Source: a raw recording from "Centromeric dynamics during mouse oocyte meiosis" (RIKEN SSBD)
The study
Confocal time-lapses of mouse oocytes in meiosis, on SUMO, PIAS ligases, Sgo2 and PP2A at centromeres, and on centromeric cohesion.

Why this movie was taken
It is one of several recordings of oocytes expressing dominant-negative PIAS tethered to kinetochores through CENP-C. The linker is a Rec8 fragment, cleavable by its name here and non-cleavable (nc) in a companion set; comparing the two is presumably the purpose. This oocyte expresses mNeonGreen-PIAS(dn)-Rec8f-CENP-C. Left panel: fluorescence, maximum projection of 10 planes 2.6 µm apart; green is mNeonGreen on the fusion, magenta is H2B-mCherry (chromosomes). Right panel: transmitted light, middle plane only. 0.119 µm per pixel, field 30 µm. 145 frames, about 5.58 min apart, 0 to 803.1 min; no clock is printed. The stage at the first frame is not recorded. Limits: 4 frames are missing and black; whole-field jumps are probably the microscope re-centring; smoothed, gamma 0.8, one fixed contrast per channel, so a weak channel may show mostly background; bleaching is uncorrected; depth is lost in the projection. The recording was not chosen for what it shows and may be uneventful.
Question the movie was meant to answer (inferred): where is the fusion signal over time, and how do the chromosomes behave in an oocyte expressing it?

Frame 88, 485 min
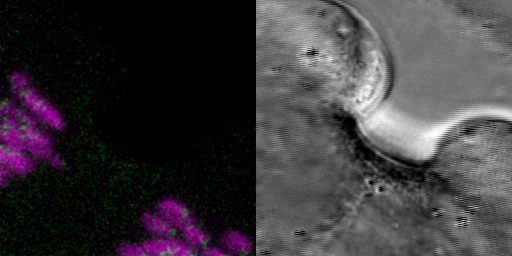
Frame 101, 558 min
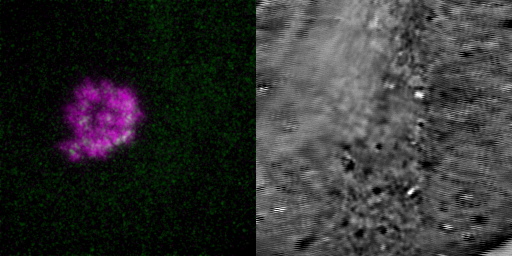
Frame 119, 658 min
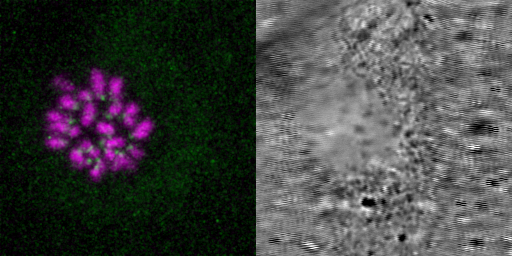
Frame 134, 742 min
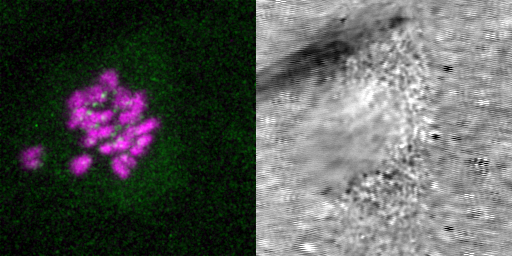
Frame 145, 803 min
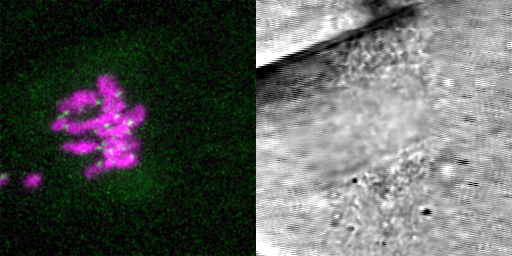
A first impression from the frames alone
A two-lobed body leaves the meiosis II group and splits into two chromatid-sized pieces without anaphase II. The frames show a two-lobed body detached by 725-731 min that resolves into two pieces at 747 min. By the earlier measurement each piece has roughly a quarter to a third of the H2B-mCherry of a neighbouring chromosome. The rest of the set shows no coordinated sister separation. Established knowledge: protected centromeric Rec8 should hold sisters together until anaphase II. Inference: one dyad has lost centromeric cohesion early, which would matter because the fusion targets a pathway linked to Sgo2-PP2A protection. Two unrelated single chromatids lying together, or chromatin fragments, remain possible.

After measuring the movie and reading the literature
One chromosome's halves probably separate early in meiosis II
In one mouse egg cell, a two-lobed chromosome slips off the meiosis II group and comes apart into two roughly half-sized pieces while the group as a whole does not divide, most likely because the link between sister chromatids failed early; the cause was not tested.

Two tests that would settle this could not be made: counting one centromere per piece, and comparison with oocytes lacking the active fusion. The claim is therefore about one body in one oocyte, and its cause is untested.

In meiosis II each chromosome should remain a pair of joined sister chromatids until anaphase II. Here anaphase I occurs at frame 87, and the chromosomes re-form a group by 112. At frame 129 a body at the lower edge already has two lobes about 1.8 µm apart. It detaches by 130-131, the lobes lie close together in 133-134, and they are clearly parted in 135, about 4.5 h after anaphase I. One piece moves outward; the other lies beside the plate in 136 and is lost. The set does not divide.

Size fits a dyad giving two chromatids. The body is about one average chromosome, and in a common aperture the outer piece has about half its signal. The first reader's comparison used an unusually large neighbour. Measured the same way, that neighbour also shows two peaks at times, but about 1 µm apart and never parted. Against the reading, the pieces sum to less than the body in 135, fusion foci are too near noise to count, and coarse projection could make two independent chromatids look joined. It could not make the gap.

The full sequence was not tracked in any of five other movies; one non-cleavable movie has a candidate. Small bodies off the plate are more common: four of five movies, both linkers, none late in L23. Their size is near half a mean dyad only in L10 (0.48); in L51 and L24 it is 0.64 and 0.68, so some may be small whole dyads. This supports weak cohesion or poor alignment in the series without proving either, and does not compare linkers.

Premature separation of one dyad is the best reading, about 70%. Chromatids already free before frame 129 are the main rival.

The probable source, Ding et al 2018, was not readable; a later paper credits it with showing that SUMO and PIAS maintain pericentromeric cohesin after anaphase I. The nearest paper read shows sisters separating, scattering and realigning in live MII eggs with reduced Rec8, and separated chromatids in 2 of 20 control young eggs; another gives 8% in young oocytes. One such event could be background. All that is left as new is its late timing, from a single case. The original z-stack and inactive-fusion oocytes would decide.

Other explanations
(1) Two single chromatids already free before frame 129, from different dyads or made at anaphase I: about 16%. For: small stragglers at frame 87, small objects in the set from 112, lobes already resolved in 129. Against: two near-equal lobes stay together for six frames and sum to about one chromosome. (2) One small intact dyad changing orientation, with an unrelated piece near it in 135: about 11%. For: coarse z, loss of the second piece after 136, and the neighbour shows two close peaks in 136-138. Against: the outer piece has about half the body's signal (74 against 134-151). (3) Fragments without centromeres, or debris: about 3%; the outer piece carries a focus in 136. (4) Display or field artefact: under 1%.

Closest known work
PMC9858517 (opened), the nearest: live H2B imaging of MII mouse eggs with partial Rec8 degradation shows gradual sister separation, dispersal and realignment; 2 of 20 DMSO-treated young eggs had at least two separated chromatids. Same: chromatids leaving and rejoining the plate in MII. Differs: Rec8 degradation and actin, not PIAS.
PMC12436617 (opened): cites Ding 2018 for SUMO/PIAS and reports single sister chromatids in MII when separase is not inhibited. Differs: separase manipulation, spreads.
PMC5454377 (opened): premature sister separation in 63% of old and 8% of young MII oocytes. Differs: age and securin.
PMC8629431 (opened): live imaging of single chromatids forming when centromeric Rec8 is lost; differs in manipulation and occurs across a division.
Left as new: only the late timing of one split in a PIAS-perturbed oocyte, n = 1.

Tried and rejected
Counting fusion foci per lobe: inconclusive, background peaks reach 7-12 SD. Counting 20 dyads by watershed: 21-26 objects of widely varying size, too coarse to count free chromatids. The first reader's 'quarter to a third of a neighbour': roughly reproduced (0.30 and 0.17 thresholded), but the neighbour is large, so weak alone. My earlier wording that stray pieces in four movies are chromatid-sized: narrowed after sizing them. Automated counts of small bodies are also triggered by spread groups (L23 frames 93-99), so late frames were checked by eye. Late 'main' stray objects in a check include the neighbour dyad. L17 was not counted automatically because its chromosomes leave the field.

